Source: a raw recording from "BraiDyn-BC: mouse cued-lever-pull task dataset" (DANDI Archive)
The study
Water-restricted, head-fixed mice learn over 15 sessions to pull a lever with the right forelimb within 1 s of a tone and hold it for a water drop, while activity across the dorsal cortex is imaged. The collection was made to relate cortex-wide activity to movement and learning; this excerpt was not chosen for what it shows.

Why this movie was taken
It samples training day 2 (78 of 135 trials rewarded) in awake male VG1-GC#78 (VGluT1-Cre::Ai162, 198 days old). GCaMP6s in excitatory neurons reports population calcium, not single cells, through the intact skull. Left panel: blue-excited fluorescence, fixed contrast. Right panel: blue minus violet dF/F (reduces blood-flow signals; some remain on vessels), against each pixel's 25th percentile in the clip, -6.4% (black) to +24.8% (white). Olfactory bulbs top, visual cortex bottom, left hemisphere left. 199 frames, 0-59.4 s, each averaging 9 raw frames (about 0.3 s), so faster events blur. Scale not recorded. Tones (0.2 s), each followed by a successful pull: 3.8, 9.7, 49.1, 54.7 s; water: 4.2, 10.1, 49.4, 55.2 s. Pulling bouts also occur between tones, the longest at 17.8-25.2, 32.3-39.0 and 41.1-45.8 s. Licks and body movement were logged.

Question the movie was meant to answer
Does cortical activity change around tones, pulls, licks, water or body movement, and if so where and when?

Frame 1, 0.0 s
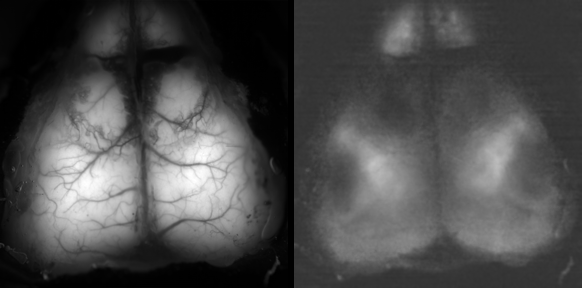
The dorsal cortex of this awake mouse is already active before the first tone (3.8 s), in a patchy but nearly mirror-symmetric pattern. The signal comes from VGluT1 excitatory neurons. When they fire, calcium enters and GCaMP6s brightens, so each pixel sums many cell bodies, dendrites and axons, and decays over roughly a second rather than following single spikes. Frontal motor areas drive the forelimb and tongue, somatosensory areas behind and lateral to them receive touch and limb feedback, and visual and retrosplenial areas lie further back. Callosal and thalamic connections help couple the hemispheres. The experiment asks how these areas engage when a thirsty, still-learning mouse hears a tone, pulls and drinks.

At this moment calcium is highest in an oblique band in each hemisphere, probably limb and trunk somatosensory cortex reaching into parietal cortex. Visual cortex is moderately raised, while frontal motor cortex and a lateral patch, possibly barrel cortex, sit near their low baseline. The olfactory bulbs are also raised, the left more, perhaps through sniffing. Posture, small movements or arousal could drive the somatosensory band, but one frame cannot separate these from spontaneous activity. The raw fluorescence mainly shows expression and overlying vessels.

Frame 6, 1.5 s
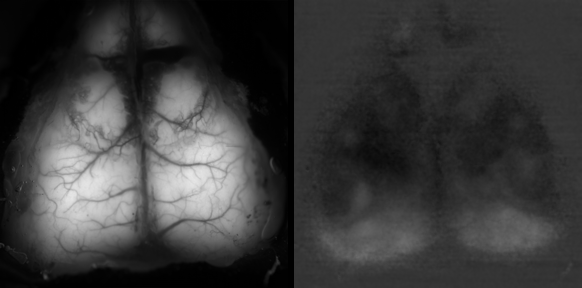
The cortex drops out of its opening active state into a quiet one. No tone, pull or lick is logged in these 1.5 s and body movement is about half the session average, so the fall is probably internally driven, or the tail of something that began before the clip. The areas do not fall together. The somatosensory-parietal band loses calcium from the first frames, about half to three quarters of it within 0.6 s, while visual cortex brightens by 0.3 s, stays raised until about 0.9-1.2 s and then fades, leaving it the most active region. The centre of activity therefore shifts backward in both hemispheres. This could be a travelling wave or separate areas switching off at different times.

Frontal motor cortex and the lateral, possibly barrel, patches dip slightly below their reference level early and stay near there, while forelimb somatosensory cortex between them sinks lowest. Such dips probably mean excitatory neurons losing synaptic drive or being inhibited, as in quiet wakefulness, although residual blood-flow signal could contribute. The fading is about as fast as GCaMP6s decay, so firing may have stopped sooner. The olfactory bulbs fade stepwise, the right reaching reference by 0.9 s and the left falling sharply only at 1.5 s.

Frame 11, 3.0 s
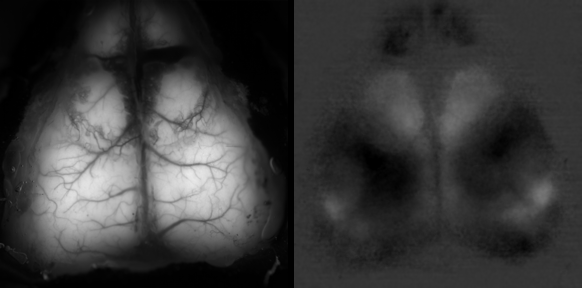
The anterior cortex falls quiet almost together, then medial frontal cortex re-engages, still 0.8 s before the first tone, so this cannot be a response to it. The quiet state was not complete at 1.5 s: by 2.1 s frontal, somatosensory and lateral areas plunge well below reference, while a focus in each lateral visual cortex, stronger on the right, stays active. Such a regional trough probably reflects shared loss of synaptic drive or inhibition, though a drop this abrupt could include movement or residual blood-flow signal.

Recovery is ordered. Small, paired medial frontal patches, probably secondary motor cortex, emerge by 2.4 s and grow into bilateral bands by 3.0 s. Somatosensory cortex remains low, arguing against strong limb feedback. Meanwhile the visual focus fades and activity appears further lateral and forward, perhaps higher visual or auditory-temporal cortex. The olfactory bulbs stay low. Frontal activation could reflect spontaneous dynamics, movement preparation or anticipation; callosal coupling may help explain its symmetry.

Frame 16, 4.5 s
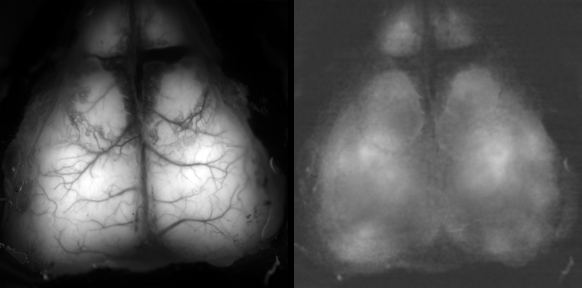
The cortex passes from frontal activation to a widespread active state as the mouse pulls, licks and receives water. Frontal motor cortex was already strengthening on both sides by 3.3 s, before the 3.8 s tone, so the tone did not start this rise. No pull or lick is logged before 4.0 s and body movement is low from 2 to 4 s, which favours preparation, anticipation or spontaneous activity over an overt uncued movement. Activity then spreads backward and laterally, without a distinct new auditory focus at the tone.

By 3.9 s a focus stands out at the rear outer edge of left frontal cortex, strongest at 4.2 s, as the logged pull and spout contacts begin. This is probably forelimb sensorimotor cortex, opposite the pulling right limb, combining motor output with touch and limb feedback; its right counterpart catches up by 4.5 s. Around and after water (4.2 s), the posterior trough fills, somatosensory cortex brightens on both sides, most broadly on the right, and frontal activity recedes. Left visual cortex and the olfactory bulbs also rise, the bulbs abruptly. Licking, posture, sniffing and arousal could all contribute; bright vessel edges at 4.2 s suggest some movement or blood-flow residue.

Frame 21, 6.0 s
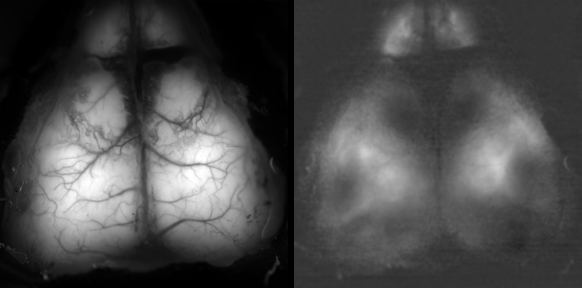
In the 2 s after water, widespread activity gives way to body-related somatosensory cortex, probably driven by touch and proprioceptive input as the mouse drinks, releases the lever and moves its body, which it does at more than twice the session average from 4 to 6 s. Both hemispheres strengthen there from 4.8 s, peaking around 5.1 s. On the left, two foci separate: a small anterolateral one, probably forelimb cortex, and a larger one behind and medial to it, probably hindlimb or trunk. This second focus and the right-sided response suggest more than feedback from the pulling limb.

Frontal cortex meanwhile loses calcium, its anterolateral edges dipping below reference at 5.4 s, and visual cortex fades. By 6.0 s the left foci weaken while an anterolateral band stays active on both sides and medial frontal cortex is low. The band lies near the tongue-jaw sensory area mapped in other mice (PMC6859494). Spout contacts ran from 4.1 to 5.4 s, so licking could have recruited it, with slow calcium decay or mouth movements away from the spout keeping it up afterwards. The likely barrel patches remain comparatively quiet. The olfactory bulbs brighten further, left first, then both, consistent with sniffing but not proof of it.

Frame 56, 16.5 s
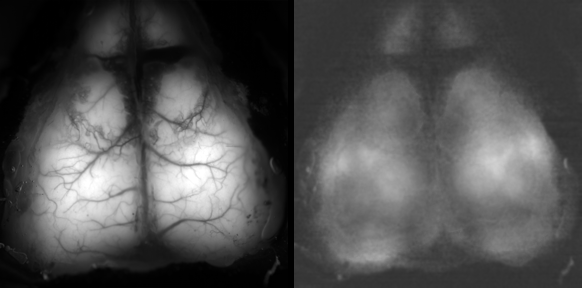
The cortex shuts down after the first reward, switches on again with the second trial, falls silent and then reactivates as the mouse pulls and licks with no tone. Visual cortex falls first, well below reference by 6.6 s, while an anterolateral band lasts to about 7.5 s, two seconds past the last spout contact (5.4 s), so licking alone does not explain it. The rest is quiet by 9 s.

Unlike trial one, frontal cortex shows no rise before the 9.7 s tone. It comes on at 9.9 s together with the likely barrel patches as the pull begins, so tone, pull or whisking could drive it. Somatosensory cortex follows and peaks at 11.4 s on both sides, during licking (10.2-11.5 s) and strong body movement. The right, probably forelimb, focus is about twice as strong as the left, so this phase is not simply feedback from the pulling right limb. By 12.6 s activity again recedes to the anterolateral band, and the olfactory bulbs peak late, at 12.0 s.

Visual cortex again drops first. A brief pull (13.4-13.6 s) brings only a small rise before everything falls by 15.0 s. Recovery starts in paired frontal patches at 15.6 s, just before a pull (15.8-16.7 s) with licking (15.9-16.9 s), and somatosensory and visual cortex are active by 16.5 s. This looks like a self-initiated attempt.

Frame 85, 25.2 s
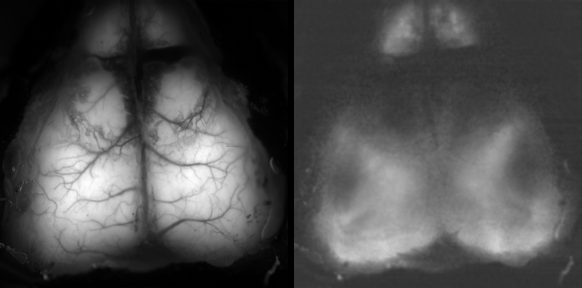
The cortex runs through another complete cycle without a tone or water, and body movement rises and falls with it. Somatosensory cortex is already strong at 17.1 s, more on the right, after the brief pull with licking, and by 18.3-19.2 s it is intensely active on both sides, beyond the display range on the left, with visual cortex raised. Body movement is at its highest here (16-20 s). Lateral frontal motor cortex dips below reference, and the likely barrel patches stay comparatively quiet.

From 20 to 22 s the mouse's body is nearly still although the pulling bout (17.8-25.2 s) continues. Somatosensory cortex collapses by 20.7 s, below reference in most parts, as do the bulbs, while right visual cortex lingers until 21.6 s. Lever engagement therefore does not hold this cortex active; body movement and its sensory feedback probably matter more. Frontal patches return at 20.7-21.0 s and grow to 22.8 s. Activity is widespread by 23.7 s, as licks (23.2-23.4 s) and body movement resume, then frontal cortex fades while somatosensory cortex, visual cortex and bulbs stay raised.

The sequence does not need reward. Recoveries from frontal cortex have come about 5-7.5 s apart, suggesting an arousal or movement rhythm. Slow vasomotion could contribute, though the ordered regional shifts argue against blood flow alone.

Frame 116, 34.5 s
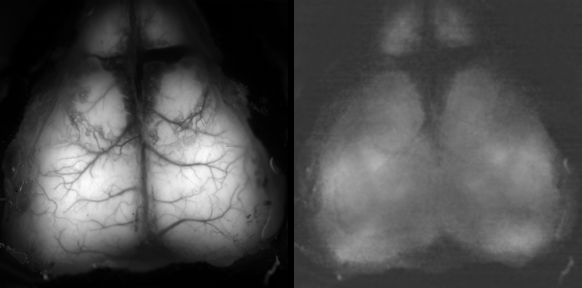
The cortex completes one front-to-back cycle between the two longest pulling bouts and starts another as the second begins (32.3 s), so sustained pulling is not needed. Paired frontal areas and the likely barrel patches come on at 27.0 s, just before a brief pull (27.3-27.6 s), while somatosensory cortex is at its trough. Frontal activity then builds to 29.4 s, the strongest front-of-brain response so far, and spreads laterally just before another brief pull (29.5-30.0 s) with licks (29.7-29.9 s). By 30.0 s somatosensory foci join on both sides, and by 30.6 s frontal cortex fades. Body movement stays below average throughout, so this somatosensory phase needs little whole-body movement, though it is weaker than the one near 19 s.

Activity then collapses, with visual cortex reaching the deepest trough at 32.4 s, probably through lost synaptic drive or inhibition. Medial frontal patches re-emerge then, more weakly than at 29.4 s, so frontal amplitude does not simply track lever pulling; a build-up towards a pull or a lick attempt, or arousal, may matter. Activity is widespread by 34.5 s as licking resumes. The bulbs again lag, falling below reference by 32.7-33.0 s before recovering.

The likely barrel patches, quiet at 25.2 s, stand out at 27.0 and 28.5 s and are strong at 34.5 s, possibly reflecting whisking.

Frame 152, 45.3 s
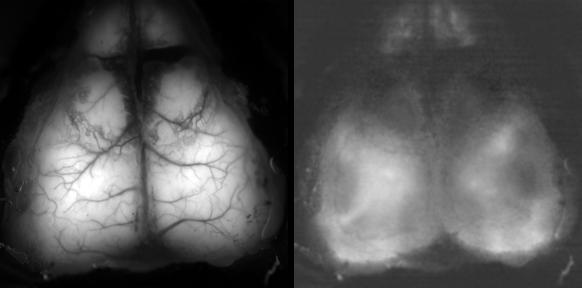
The cortex switches off and on three times in this interval, and only one of the three recoveries clearly begins in frontal motor cortex. Somatosensory cortex and the likely barrel patches peak together near 35.1 s, just after licks and with raised body movement. Frontal cortex then fades first, and by 37.2 s the whole anterior half lies well below reference, in mid-bout, while visual cortex stays active. From 37.8 s somatosensory cortex returns on both sides, most strongly in a right, probably forelimb, focus by 39.0 s, while frontal cortex stays near or below reference.

After the bout ends (39.0 s) frontal cortex is low by 40.2 s and somatosensory cortex reaches its trough by 40.8 s, with visual cortex still active, more on the left. Here paired frontal areas do lead, at 40.5-40.8 s, just before the next bout (41.1 s). Activity is widespread by 42.3 s, with the bulbs again late.

Anterior cortex collapses again at 43.8 s, mid-bout. By 44.4 s somatosensory cortex recovers on both sides while frontal cortex stays low, and by 45.3 s the left is broadly stronger, during strong body movement (44-46 s). A front-to-back sequence is therefore not obligatory. Persisting visual activity suggests partial shutdowns, perhaps restarted by limb feedback or thalamic drive. The likely barrel patches, recruited at 35 s, stay comparatively quiet at 39.0 and 45.3 s, so lever pulling does not reliably engage them.

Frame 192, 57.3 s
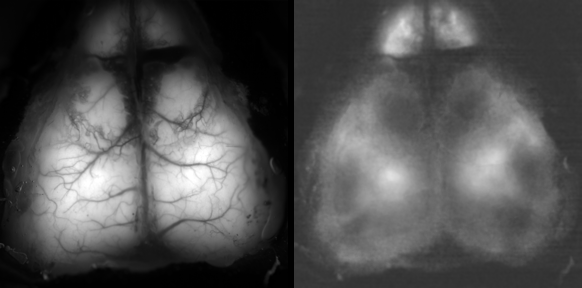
The cortex runs through the third and fourth trials, and in both frontal cortex rises before the tone. After a partial shutdown at 46.5 s, paired frontal areas and midline, probably retrosplenial, cortex build from 46.8 s while limb somatosensory cortex stays low. Medial frontal activity reaches its highest level in the movie at 48.9 s, about two seconds after it began and just before the 49.1 s tone, with no pull or lick logged, so the tone cannot have caused it; preparation or anticipation is plausible. As the mouse pulls (49.2 s) and drinks, activity passes to somatosensory cortex on both sides, peaking about 50.7 s with strong body movement, and the bulbs peak at 51.3 s.

By 52.2 s right visual cortex is below reference while an oblique somatosensory band lingers; by 52.8 s the anterolateral cortex has dropped too. Paired medial frontal areas re-emerge by 53.4 s and are clear at 54.3 s, before the 54.7 s tone, though more weakly than before the third.

The likely barrel patches stand out by 54.9 s and at water (55.2 s), possibly from whisking, then fall quiet relative to their surroundings. A left, probably forelimb, focus is joined by a hindlimb or trunk focus, and both hemispheres peak near 56.4 s, during body movement, as frontal activity fades. The bulbs again rise late. Bright midline vessels around 55.2 s indicate residual blood-flow signal or movement.

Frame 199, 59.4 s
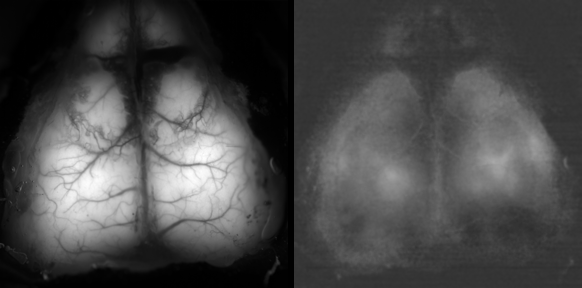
The cortex shuts down from the back after the fourth reward, then switches on again within about 0.6 s with no tone or water, but with a new pull (from 58.7 s) and a lick (59.2 s). Visual cortex loses calcium first, more on the right, and is below reference by 57.9 s while the somatosensory foci fade. An anterolateral band remains on both sides at 58.2 s, much as after rewards one and two. It lies near tongue-jaw cortex, but spout contacts ended at 56.2 s, so swallowing, other mouth movements or slow decay would be needed to tie it to drinking. By 58.8 s nearly all areas are at or below reference, probably through shared loss of synaptic drive or inhibition.

At 59.1 s weak frontal patches and a left somatosensory focus, probably hindlimb or trunk, rise together, and by 59.4 s activity is widespread, with right visual cortex lagging. This restart shows no clear frontal lead, suggesting a common drive such as arousal or the self-initiated pull itself, though 0.3 s averaging could hide a short delay. The bulbs fall late and remain low, as in earlier cycles.

Across the clip, tones and rewards fall within a recurring cycle that also runs without them, often alongside self-initiated pulls, licks or body movement.

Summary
Excitatory neurons across this mouse's dorsal cortex switch repeatedly between a widespread active state and a trough, with active peaks about every 3-7 s. Thalamic input, callosal links and shared arousal or movement signals probably coordinate the areas, since both hemispheres mostly change together. After the opening activity fades (0-2.1 s), sensorimotor cortex shows about eleven further large active episodes and is entering another as the clip ends.

In most cycles paired frontal motor areas recover first (for example 2.4, 15.6, 27.0, 40.8 and 46.8 s), and limb and trunk somatosensory cortex follows, on average 0.6-0.9 s later, peaking as frontal cortex fades. At 37.8, 44.4 and 59.1 s no clear frontal lead is visible, and in two resting recordings of the same mouse this lead is weak or absent, so the order is common during the task but not obligatory. The strongest somatosensory activity, near 19 s, comes without tone or water, when body movement is greatest. Troughs probably reflect lost synaptic drive or inhibition.

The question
Yes for body movement, partly for the rest. Somatosensory limb and trunk activity closely follows logged body movement in 2 s averages (correlation 0.85-0.93, against at most 0.51 when the traces are shifted in time), including outside trials. Medial frontal cortex follows it only weakly (about 0.3) and anterior frontal cortex barely. This does not show which causes which. Somatosensory cortex on both sides peaks 0.9-1.3 s after water (5.1, 11.4, 50.7, 56.4 s), when the mouse also licks and moves.

Frontal cortex rises before three of four tones (3.8, 49.1, 54.7 s), so those tones did not start it. At 9.7 s it was flat until the pull began, so tone and pull cannot be separated. Other widefield work also finds cortical change seconds before self-initiated lever pulls (PMC9671502). A left, probably forelimb, focus leads clearly only in trial one; in trial two the right becomes twice as strong. Sustained pulling does not hold the cortex active: it collapses mid-bout at 20.7, 37.2 and 43.8 s. No distinct tone response is seen, and 13 missed tones in another, non-pulling mouse show none either. With four trials, pull, licking, water and posture remain confounded. Licking does not explain the anterolateral band simply, since the band outlasts spout contacts.

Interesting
1. Two processes may overlap: a somatosensory response tied to body movement, and frontal build-ups that precede pulls or tones and also occur at rest. I am confident of the movement link, less of the frontal role. Fit both to the full-rate load, lever, lick and pupil traces, and inspect the violet channel for vasomotion. The uncorrected blue signal shows the same cycle, so the subtraction did not create it.

2. The olfactory bulbs usually peak after somatosensory cortex (eight of eleven cycles, about 0.3 s on average, for example 6.3 after 5.1 s and 51.3 after 50.7 s), but near 18 s they peak first. Bulb output activity follows sniffing in awake mice (PMC3610170), so sniffing that accompanies movement could explain this. Confidence is moderate in the lag but low in the cause, because labelling and calcium kinetics may differ in the bulb. Record respiration and measure the lag across sessions.

3. The likely barrel patches sometimes light up with frontal cortex while limb cortex is still in its trough (27.0, 28.5, 54.9 s), yet stay quiet inside active surroundings elsewhere (25.2, 39.0, 45.3 s). Whisking may gate them: in other mice brief whisking accompanies whole-body twitches and can also be triggered by tones (PMC13326863). I am fairly sure of the dissociation, less of the area's identity. Map barrel cortex with whisker stimulation, then film whisking or trim the whiskers.

